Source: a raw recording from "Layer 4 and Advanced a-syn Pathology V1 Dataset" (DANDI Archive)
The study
Alpha-synuclein preformed fibrils, which seed Lewy-like aggregates, were injected into mouse primary visual cortex (V1). Neuronal calcium was then imaged in vivo, in layer 4 (Scnn1a-Cre:GCaMP8s mice, 3-6 months after injection) and at an advanced stage (Thy1-jRGECO1a mice, 11-13 months).

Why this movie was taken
It is one of many runs, not chosen for its content: spontaneous run 01 of live mouse 1304 at 3 months. The file does not say whether this mouse got fibrils or was a control. Two-photon imaging shows GCaMP8s, targeted mainly to layer 4 excitatory neurons; it brightens when they fire and does not label aggregates. Left: fluorescence, fixed contrast. Right: the same field as dF/F against each pixel's 30th percentile in this clip, black 0% to white +129%; fine speckle is noise and embossed edges are tissue motion. No stimulus is listed. Raw frames 1973-2572 of 3000 (10 Hz) were averaged in fours: 150 frames, 0.4 s apart, clip time 0-59.6 s. Frames were rigidly aligned (shifts up to 5 px), smoothed and downsized; bleaching is uncorrected. Averaging blurs fast events. Scale is not recorded; the view may be rotated or mirrored.

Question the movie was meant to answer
What spontaneous calcium activity, if any, do the labelled cells show over this minute, where and when, and is any of it coordinated between cells?

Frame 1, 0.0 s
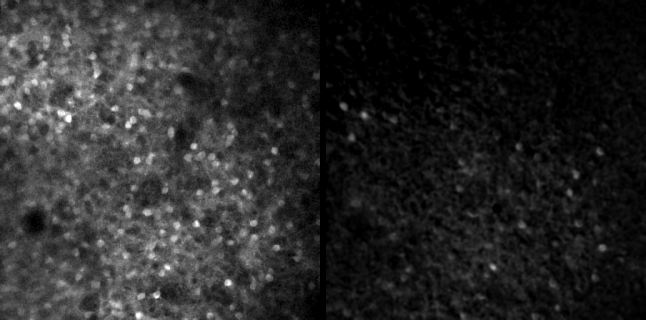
These are mainly layer 4 excitatory neurons of mouse primary visual cortex, the cells that receive much of the visual thalamus's input and pass it on within the cortex through local recurrent and ascending connections. When one fires, voltage-gated channels admit calcium, GCaMP8s binds it and brightens, and pumps and buffers then clear it. The labelled cells appear as small round somata set in a diffuse haze of neuropil, the mixed dendrites and axons; the larger dark gaps are probably blood vessels, and smaller ones unlabelled or dim cells. With no listed stimulus, the run asks what this network does on its own. In other work, alpha-synuclein aggregates can disturb synapses and excitability, but this mouse's treatment is unknown and the aggregates are not labelled.

At this moment, the network is in a quiet, sparse state. Only a scattering of somata stand above their own baselines, including a small group at one side of the field and several separated cells across the opposite half, while most neurons, including many with bright resting fluorescence, show little change. That resting brightness probably reflects indicator level and resting calcium as much as firing. The neuropil is only faintly raised, most visibly in a small central patch. One frame cannot say whether the active cells fired together or are at different stages of decay.

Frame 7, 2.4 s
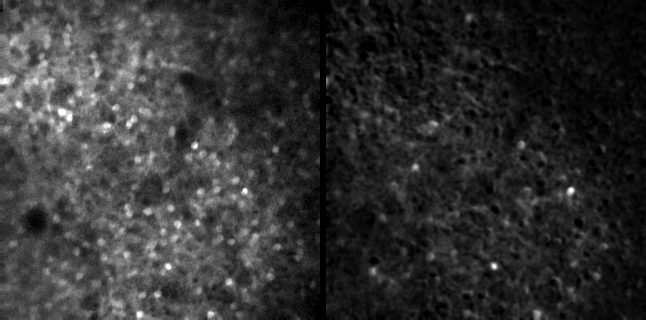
The active cells are running on separate schedules rather than firing as one ensemble. One soma low in the field brightens over the first second or so and stays high to the end. GCaMP8s clears calcium within a fraction of a second to about a second after a short burst in other work, so this cell is probably firing repeatedly. A second soma, across the field, starts only weakly raised, then climbs steeply from about 1.2 s to near its peak at 2.0 s, as if a burst has recruited it. The small group at one side stays modestly raised until about 1.6 s, then fades.

From 2.0 s the haze between cells also rises, but dark pits and rims appear around many somata, and some resting cells vanish while others appear. The tissue has moved, probably partly in depth, perhaps because the mouse moved. The newly bright cells and the neuropil rise at 2.4 s, and the group's late fading, therefore cannot yet be read as coordinated changes in activity.

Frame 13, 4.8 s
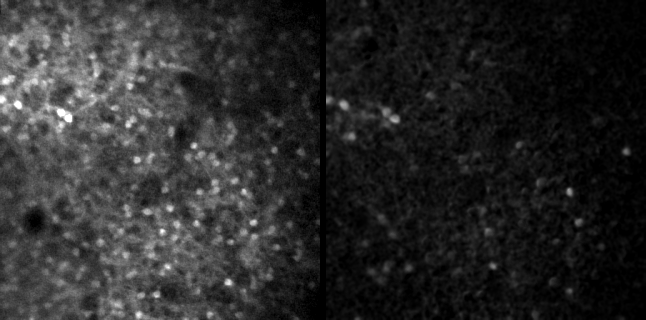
A small local group has now become active almost together, the first hint of coordination among otherwise separate cells. Near one edge of the field, two somata brighten by about 4.0 s, and by 4.8 s several neighbours, including a touching pair, are also well above baseline. Shared thalamic or local recurrent input could recruit such a group, but one near-coincidence could be chance.

The group starts during a brief neuropil rise across the whole field, about 18–24% above baseline at 4.0 s and 5–12% by 4.8 s. A pulse of shared input would fit, yet resting somata blur somewhat at 4.0–4.4 s, so a focus change may add to the haze. By 4.8 s they are sharp again while the group stays bright, and the pair was already visible at rest, so a calcium rise is more likely than cells merely coming into focus.

Elsewhere the turnover stays staggered. The low soma drops after 2.4 s, while the one across the field holds high until about 3.6 s, then dims, consistent with sustained firing that slackens as calcium is cleared. Another peaks near 2.8–3.2 s and fades; two more appear around 3.6 and 4.0 s.

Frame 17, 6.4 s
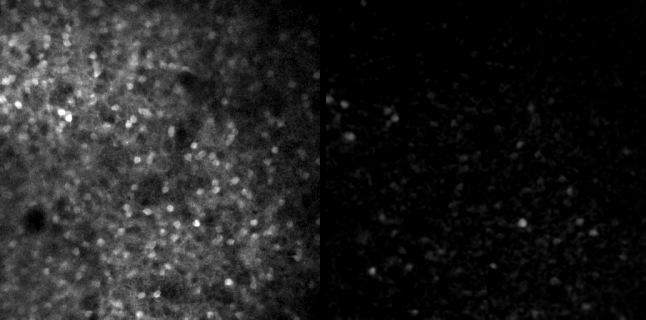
The local group that rose almost together now winds down cell by cell, so its neurons probably shared a start more than a common firing pattern. The touching pair stays high through 5.2 s, with faintly raised neuropil between it and the edge cells, then fades unevenly and is dim by 6.4 s. One edge soma drops by 6.0 s, while two others, including the one lowest in the group, stay raised to the end. A common input followed by different amounts of continued firing would fit, though chance overlap is still possible.

Elsewhere, turnover continues. Two earlier active somata in the opposite half fade, while two widely separated cells low in the field brighten around 5.6–6.0 s and remain high at 6.4 s; one such overlap does not show coupling. The neuropil falls to near baseline by 6.4 s, suggesting less summed local activity, but motion edges at 6.0 s mean a focus shift may contribute.

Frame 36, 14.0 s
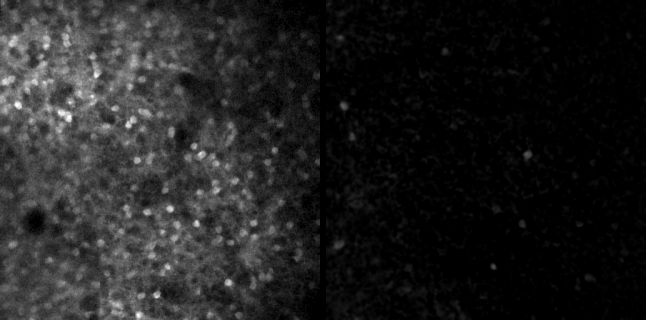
The network falls into a brief, nearly silent lull, then restarts as isolated cells rather than as a field-wide burst. The two widely separated low somata have largely faded by 7.6 s, while three neurons of the edge group stay raised; by 8.8 s these too are near baseline, and the neuropil is dark. A shared dip in thalamic or recurrent drive would fit, though a small focus shift could contribute.

Firing then passes between distant cells. A soma at the opposite edge peaks at 10.0–10.4 s and is fading at 11.6 s, and one near the centre is bright at 12.8 s and lower at 14.0 s, consistent with short bursts followed by calcium clearance. One edge soma returns weakly by 11.6–12.4 s; at 12.8 s a neighbour at the earlier active site is raised too, but the touching pair does not clearly rejoin. This modestly supports shared input to part of that group, although speckle and motion texture also increase then.

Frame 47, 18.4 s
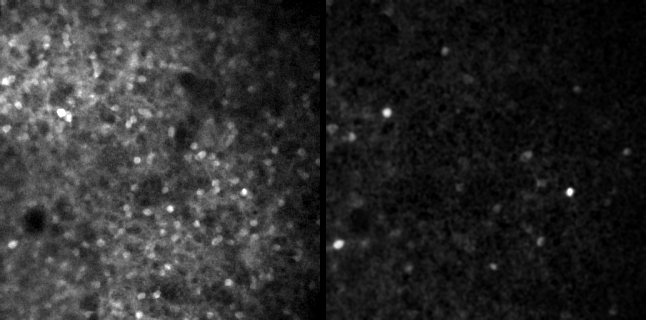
The network shifts from low, lingering activity to strong firing in a few isolated neurons. A soma near the centre, modestly raised at 14.0 s, climbs by 14.8 s, stays high to about 16.8 s and fades by 18.4 s, outlasting a single brief burst and so probably reflecting repeated firing. A second, lower in the field, follows a weaker, similar course.

Two neurons in opposite halves then reach high calcium by 17.6 s. One was faintly raised at 16.8 s, the other not visibly so, and both remain bright at 18.4 s. The soma touching the first stays near baseline, which argues for single-cell firing over a focus change. A third, at the field's edge, jumps only by 18.4 s after a weak, fading signal.

The close onset of the distant pair could reflect shared drive, but one coincidence may be chance. The faint neuropil haze rises at 16.8 s, falls at 17.6 s and returns at 18.4 s, so it does not track these cells and shows no clear population event.

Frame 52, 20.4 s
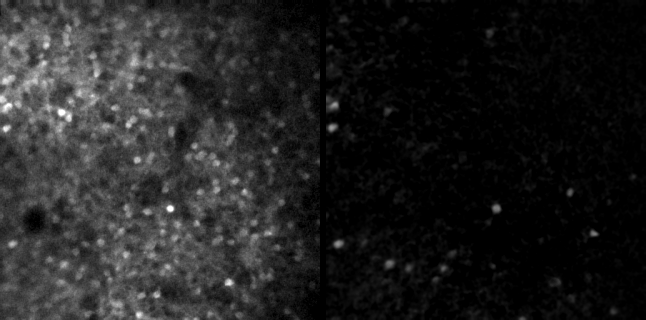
The active cells are changing over again. The bright pair from opposite halves shared a near onset and now also falls nearly in parallel: both drop through 18.8 s to well under half their peak by 19.2 s and are faint by 20.4 s, as when both stop firing and calcium is cleared. This adds some weight to shared drive, but tissue motion at 18.8–19.2 s may exaggerate the drop, and one matched event can still be chance. The edge cell that jumped at 18.4 s declines more gradually, probably because some firing continues as calcium is pumped out.

Two neurons at the same margin follow each other: one jumps at 18.8 s and peaks around 19.2 s as its neighbour appears, and both stay raised at 20.4 s. Motion may exaggerate their onsets, but their persistence after it settles favours real firing. Neuropil brightening at 18.8–19.2 s is more doubtful, since it comes with motion edges and darkening across the field.

By 20.4 s the neuropil is near baseline, yet a soma near the centre has climbed and several low in the field are weakly raised, perhaps a loose local grouping.

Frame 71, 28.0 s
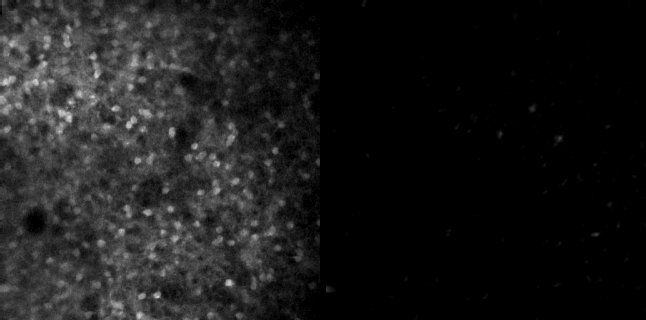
The network drops into a second lull, deeper than the one near 8.8 s, as most active neurons fade within about a second and few replace them. Ten or more of some 120 tracked cells are active up to 21.6 s, but only about three at 22.0 s and none strongly at 22.8 s, more joint fading than independently timed cells would give. Both neurons at the margin are still raised at 21.6 s, having held calcium for over 2 s, so they probably fired repeatedly. They are faint or gone by 22.8 s, as are the central soma and the loose low group. A soma in the brightly labelled region flares at 21.6 s and is largely spent by 22.8 s, as after a short burst.

The quiet is not complete. A soma at the field's border rises from 24.0 s, is bright at 25.6 s and fades by 26.8 s, while a few cells in the dimmer half stay weakly raised to 28.0 s.

Neuropil sits below baseline at 22.8 and 26.8–28.0 s, consistent with reduced shared drive. Resting somata stay sharp at the start of the fall, which argues against a large loss of focus, though a small tissue shift or bleaching could add to the dimming.

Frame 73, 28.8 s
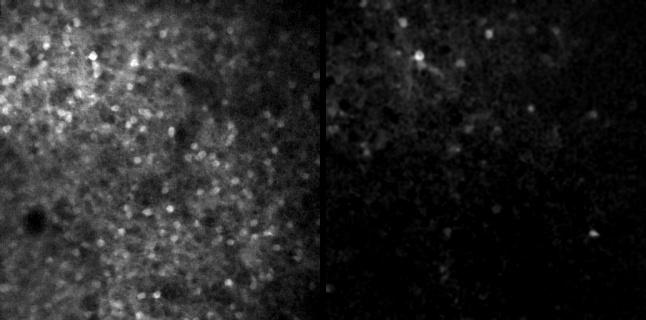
The second lull ends abruptly as neuropil rises across the whole field in one 0.4 s step, strongest in the half that includes the brightly labelled region. At 28.0 s the haze lies about 11–16% below baseline everywhere; by 28.4 s it is 8–9% above baseline in that half and has climbed back to about baseline in the opposite half. So the rise is field-wide but uneven rather than confined to one region. One soma in the bright region is moderately raised at 28.4 s and strongly so by 28.8 s, as if firing continued to add calcium. Faint linear processes brighten beside it, possibly its dendrites invaded by back-propagating spikes, though they could belong to other cells. Two more somata nearby climb by 28.8 s, while a distant one near the opposite border is already bright at 28.4 s and holds.

Renewed thalamic or recurrent drive would fit. Still, resting somata soften a little, dark pits appear among the haze and some resting cells change, so a focus shift, perhaps uneven across the field, may add to the neuropil rise, which is less secure than the strongest somatic rise.

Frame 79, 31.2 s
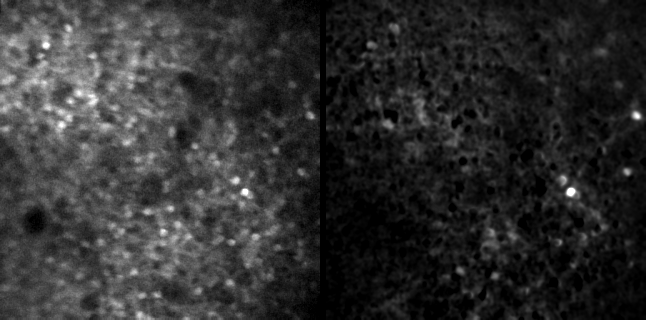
The restart at 28.4–28.8 s proves brief, and after a near-silent moment a different set of neurons takes over in the opposite half. The strongest soma of that restart dims through 29.2 s and is faint by 29.6–30.0 s, together with its bright process and the surrounding haze, as expected when firing stops and calcium is cleared. So 28.8 s was a short episode rather than a lasting end to the lull.

One soma of a close pair in the opposite half then climbs from 30.8 s and is very bright by 31.2 s, consistent with a growing burst, and its partner is raised by then. A weaker glow at 30.4 s lies on a third cell touching the first, so that cell may have started earlier. Two neurons at the nearby border climb over the same 30.8–31.2 s. Shared local or thalamic input could recruit them all.

The tissue moves from 29.6 s, and by 30.8–31.2 s resting somata lose about a fifth of their contrast and many become dark pits, so the broad haze is probably largely a focus shift. That shift could also have brought the border cells into view; the strong rise of the first soma is more secure.

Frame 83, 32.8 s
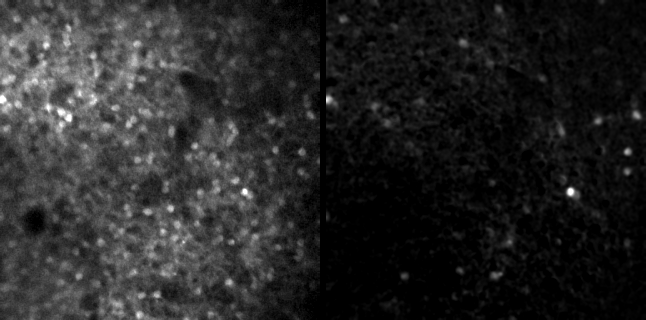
The four neurons that rose together at 31.2 s now separate, so a shared start again gives way to individual firing. The first soma of the close pair stays very bright through 32.0 s and is still high at 32.8 s, probably because repeated spikes keep calcium entering, while its partner fades from 31.6 s and is faint by the end. Both border neurons remain raised after the dark pits largely clear at 32.4–32.8 s, making the earlier worry that a focus shift had merely revealed them less likely.

The haze falls as resting somata return to view, supporting the focus-shift reading over a population event. Two more neurons near that border and one at the opposite edge, in the brightly labelled region, appear at 32.4 s; the edge cell and one border cell are bright at 32.8 s. Their activity above baseline is credible, but refocusing hides their true onsets, so their synchrony is unproven. A low soma raised from 32.0 s is already dimming, as after a short burst.

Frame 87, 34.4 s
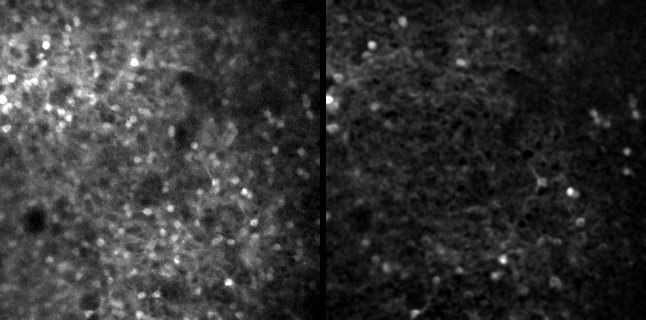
The network moves from sparse firing into its broadest co-activation so far. Between 34.0 and 34.4 s about a dozen of some 120 tracked neurons start together, along the edge of the brightly labelled region, near the centre and low in the opposite half, more than independently timed cells would give by chance. Neuropil rises with them in all parts of the field, from near baseline at 33.6 s to 16–20% above it at 34.4 s. Shared thalamic or recurrent drive could recruit such separated cells. One neuron in the opposite half shows its soma and a thin process from 34.0 s, probably a dendrite filled with calcium by back-propagating spikes.

Some tissue movement is present: dark pits appear beside some new cells, one raised soma disappears and different ones come into view. But resting somata stay almost as sharp as usual, unlike at 31.2–32.0 s, so a focus shift is the weaker explanation for the event as a whole. An upper soma in the brightly labelled region climbs from 33.2 s, before the haze rises, and stays high. The first soma of the close pair also remains bright, about 4 s after its onset, so its firing is probably sustained and independent of the newer event.

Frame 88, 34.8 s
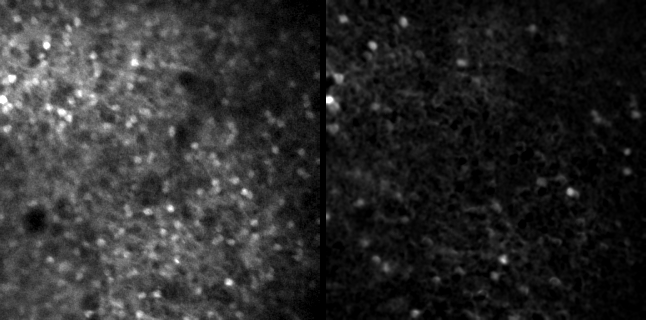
The broad rise is sharply peaked, leaving individual neurons that keep their calcium high as the haze falls by roughly half. Neuropil drops over one 0.4 s step across the field, from about 16–20% to 8–12% above baseline, so the summed activity weakens without ending. The opposite-half soma with the thin process dims sharply as its process vanishes, as after a short burst. A neighbour below it also nearly disappears, and the border neurons weaken.

In the brightly labelled region, by contrast, the very bright edge cell, the upper soma and several others stay raised with only modest dimming, so they probably kept firing or had more calcium to clear. The first soma of the close pair and one low soma also remain bright.

Falling shared input would fit. Dark pits spread through the centre and the opposite half, so tissue movement may explain some losses there, but resting somata overall stay as sharp as at 34.4 s. The persistent somata are the most credible activity.

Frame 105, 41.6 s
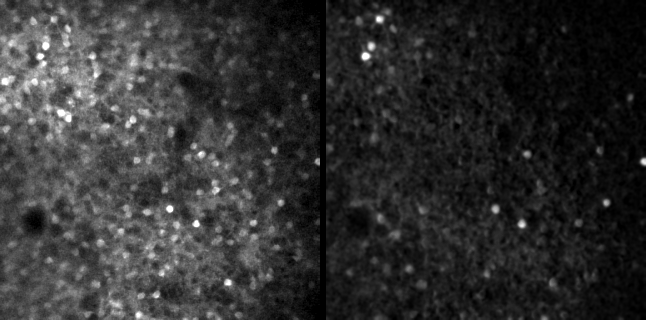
The network now settles into a sustained active state that spans the field, carried by a changing set of neurons. Neuropil is high again at 36.0–36.8 s, lower near 38.4 s and raised once more at 41.6 s, so the broad activity recurs in waves. About 17–28 of some 120 tracked cells are active at a time, against 13 at 33.6 s, and their mean signal stays above what independently timed cells would reach.

The upper soma in the brightly labelled region stays bright almost throughout. Its touching neighbour, weakly raised at 36.0 s, climbs by 38.4 s and is very bright from 38.8 s, while a third nearby cell rises between 37.2 and 38.4 s and holds. In the opposite half, border cells and a soma near the centre rise between about 36.8 and 38.4 s and also persist, so the persistence is not confined to one region. Staggered build-up followed by shared persistence suggests recurrent or slowly varying common drive more than a single trigger. Resting somata stay sharp, so focus shift is a weak explanation.

Turnover continues: the first soma of the close pair fades by 37.2 s, about 6 s after onset, and the very bright edge cell declines from 36 s. The touching pair that rose at 4.8 s is raised again at 36.8–37.2 s, then declines together. One low soma brightens most only by 41.2–41.6 s.

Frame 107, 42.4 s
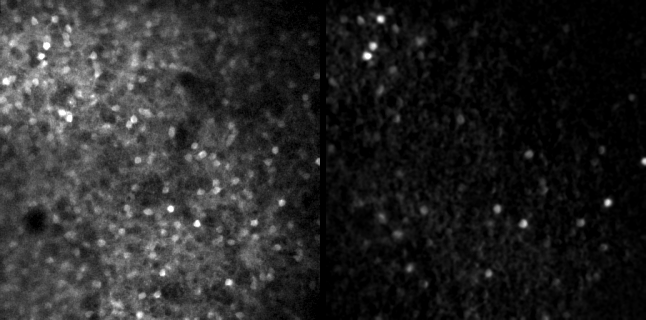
The sustained set of neurons keeps its calcium high while the surrounding neuropil falls back, so these cells' activity is separating from the summed local signal. The haze thins at 42.0 s and is near baseline across the field by 42.4 s. The upper soma in the brightly labelled region, its two nearby companions and the border cell all stay bright. Because GCaMP8s would fade noticeably over this time after a single short burst, these neurons are probably still firing, perhaps on persistent or local recurrent drive.

In the opposite half, responses diverge: one soma near the border brightens by 42.4 s and another low in the field rises modestly, while a more central one dims slightly. A few weakly raised low cells fade with the haze. Resting somata stay visible, so less shared input is plausible, although slight tissue movement means a small focus change could add to the neuropil drop. No new group starts together.

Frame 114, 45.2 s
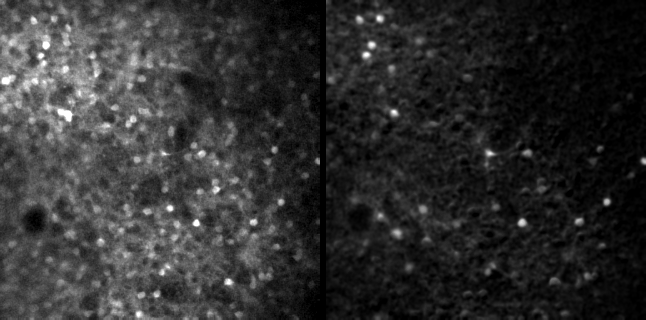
The long-firing ensemble in the brightly labelled region gains a member while two other neurons flare late. A soma beside the nearby companion, faint at 42.4 s, climbs by 43.2–44.0 s and stays bright, while the upper soma, its touching neighbour, the companion and the border cell persist. This gradual recruitment supports local recurrent or shared drive over one synchronous trigger.

Between 44.8 and 45.2 s a cell body near the centre brightens abruptly with thin processes, one curving toward a neighbouring soma. These are probably its dendrites, filled with calcium by a burst, and their proximity does not show a connection. A soma in the bright region brightens in the same step. However, motion edges spread at 44.8–45.2 s, so either cell may partly have come into focus, and their synchrony is unproven.

The more central soma of the opposite half fades while other low cells rise, so turnover remains staggered. Neuropil only fluctuates, without a clear population event.

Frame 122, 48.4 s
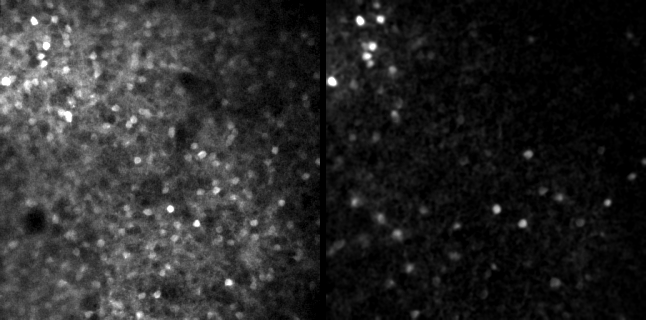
Firing strengthens in the brightly labelled region, where the persistent ensemble gains members, while several border and low cells in the opposite half weaken and others there stay high. So the active state remains spread over both halves. A cell at the region's edge, not the one that was very bright at 34.4 s, is modestly raised through 46.4 s, jumps by 46.8 s and stays very bright to 48.4 s, probably through repeated firing. A small soma beside the long-active companions emerges from 46.4 s and climbs, while others in the group brighten late. Staggered recruitment again fits local recurrent or slowly varying shared drive better than a single trigger.

The cell near the centre keeps its bright soma and process until 45.6 s, dims by 46.4 s and is nearly gone by 47.2 s, as after a short burst, though it is not clearly visible at rest and a focus change could contribute. The soma that flared with it fades more slowly, so they shared an onset at most.

The central soma that had dimmed at 45.2 s climbs again by 47.6–48.0 s. Neuropil is lower at 48.4 s, so these somatic rises do not depend on a broad burst.

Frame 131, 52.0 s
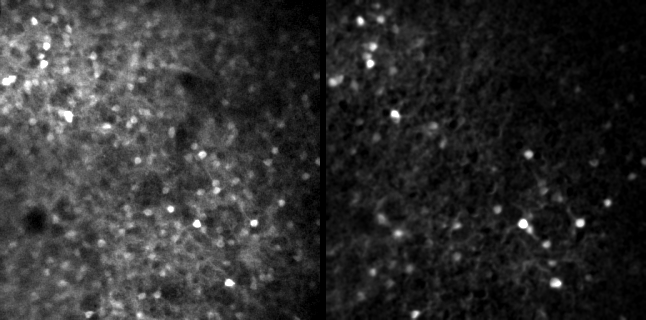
Firing now reaches its strongest level of the minute, in both halves at once. By 50.4–52.0 s about 30 of some 120 tracked cells are active, the opposite half adding strong cells while the brightly labelled region keeps or gains its own. A low soma in the opposite half is again very bright from 48.8 s. At 49.6 s a neighbour toward the border jumps, while the central soma and a border cell brighten. The first two hold their calcium, probably through repeated firing, whereas the central soma soon dims. Shared local drive could give this near-common onset, which comes as neuropil is raised over much of the field.

Thin processes beside the two sustained somata show at 49.6 s and largely vanish by 50.4 s. Dendrites can clear calcium faster than somata, but a brief focus change could also hide them.

In the bright region, the edge cell starts to fade only from about 51.2 s, and some of the upper ensemble dims by 52.0 s while other members stay high. A soma lower there climbs by 51.2 s, before motion texture spreads, and is bright at 52.0 s. Another low soma's jump, and the reappearing processes and haze at 52.0 s, coincide with that motion and are less certain.

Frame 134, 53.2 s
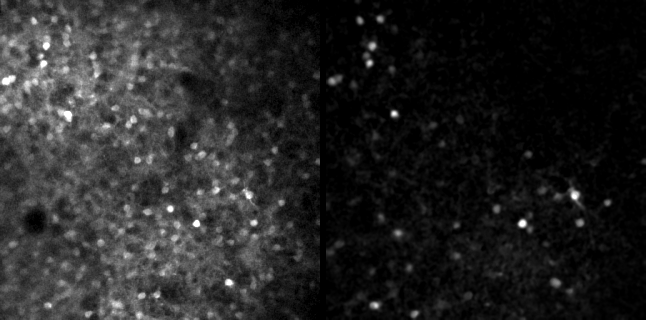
The sustained active state starts to collapse across the field while one neuron in the opposite half begins a new burst. Within about 0.8 s a dozen tracked cells in both halves drop out, more than independent timing would give, and neuropil falls from 6–16% above baseline at 52.8 s to near it. Resting somata are sharp, so withdrawal of shared drive is likelier than a focus change, though the end of the motion may add to it.

The bursting cell touches the first soma of the close pair. It is weakly raised at 52.8 s with a thin process already visible, then very bright at 53.2 s with processes on both sides. These are probably its dendrites, filled with calcium by back-propagating spikes. The same cell was raised at about 33 s, with a process on one of those sides, which makes a real burst more credible than mere refocusing. A separate low soma also brightens by 53.2 s; one overlap does not show coupling.

The long-active low soma and the one in the lower bright region hold their calcium, probably by continued firing, whereas the border-side and central somata fade and the upper ensemble dims slowly. Another low soma, bright during the motion, stays raised as it dims, which supports real activity.

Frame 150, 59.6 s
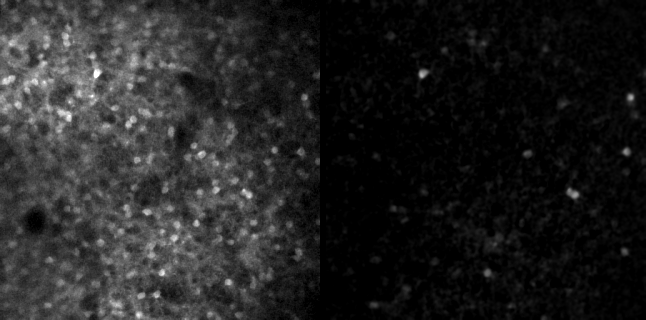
The sustained state now ends almost together across the field, leaving a few scattered neurons. Of 17 cells that were persistently active from about 39 to 51 s, in both halves, 15 fall to half by 53.6–54.4 s, and active cells drop from about 32 of some 120 at 52.8 s to 12 at 54.4 s. Neuropil reaches its lowest point near 54.0 s, 2–9% below baseline. Resting somata stay sharp, so withdrawal of shared or recurrent drive is more likely than a focus shift, and this joint stop is the clearest coordinated change of the minute. The long-active low soma and the one in the lower bright region dim sharply by 54.4 s, and the upper ensemble is almost gone by 56.4 s.

The newly bursting neuron stays very bright to 56.4 s after its processes have largely faded, which supports sustained firing. Its touching neighbour, the first soma of the close pair, climbs by 57.6 s as it weakens; both are fading at 59.6 s.

One soma in the bright region and one border cell are raised from about 57 s, and another border cell, a central soma and a low soma appear by 59.6 s. Neuropil stays low. Activity was thus sparse and staggered before about 34 s and is so again now, with a field-wide active state between; these data cannot link that pattern to alpha-synuclein.

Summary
When these mainly layer 4 neurons of visual cortex fire, calcium enters and GCaMP8s brightens; pumps and buffers then clear the calcium and the signal fades. Without a listed stimulus, the network alternates between sparse firing, lulls and one long active state. From 0 to 6.4 s separate cells take turns, and a small local group rises nearly together at 4.0–4.8 s during a brief field-wide neuropil rise. A lull near 8.4–9.2 s gives way to isolated bursts, including two distant neurons that rise at 17.2–17.6 s and fade in parallel. Most activity stops around 22 s; the deeper lull that follows ends at 28.4 s with an uneven neuropil rise across the field and a short burst in the brightly labelled half. Cells rising near 31.2 s do so during a clear focus shift. At 34.4 s about a dozen separated neurons start together with the neuropil, and from about 36 to 53 s activity stays high in both halves, with members joining and leaving. It is strongest near 49–52 s and collapses at 53–54.4 s, leaving a few scattered cells to 59.6 s.

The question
Largely answered. The movie shows spontaneous activity in scattered somata across the field, with bursts of about a second and elevations lasting several to more than ten seconds. Some of it is coordinated. Compared with the same traces shifted randomly in time, joint starts at 34.0–34.8 s (12–13 cells in 0.8 s, chance limit 9), joint stops near 22 and 53–54 s (12–15 cells) and the mean activity for most of 34.4–53.2 s all exceed chance. Resting somata stay sharp at 34.4 and 53–54 s, so a focus shift is unlikely to explain those changes. The neuropil rise at 4.0 s and the cells rising at 31.2 s are less secure because somata blur then. Correlation between cells did not fall with distance, so the coordination looks shared across the field rather than local. Two other runs of this dataset, one from this mouse, also fluctuate together more than shifted traces, so this is not peculiar to one clip. Averaging hides fine timing, shared motion may inflate the counts, and one minute from a mouse of unknown treatment says nothing about alpha-synuclein.

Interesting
First, thirteen tracked neurons, four in the brightly labelled region and nine elsewhere, are active for most of 38–50 s, and the members stop almost together. Slowly varying common drive or recurrent excitation could hold them up. I am confident of the persistence and the joint stop, but not of the cause. Spike inference on raw 10 Hz traces, and holographic stimulation of one member, would test it.

Second, one soma of the close pair and one border neuron tend to be active together (correlation about 0.5, matched by about 1% of time shifts), although the border neuron also fires alone near 10 s. They might share input, but the pair was picked after seeing the movie, so my confidence is low. Correlations across all 3000 frames would test it.

Third, the lulls and the long active state may reflect arousal or thalamic drive. In other work, visual thalamic neurons follow pupil size [PMC8152899], whereas running in darkness changed few visual cortical excitatory cells, with layer 4 resembling layer 2/3 [PMC5030095]. The cause here is speculative. Simultaneous pupil, locomotion and thalamic-axon recording, with depth-motion correction, would separate state changes from focus shifts.

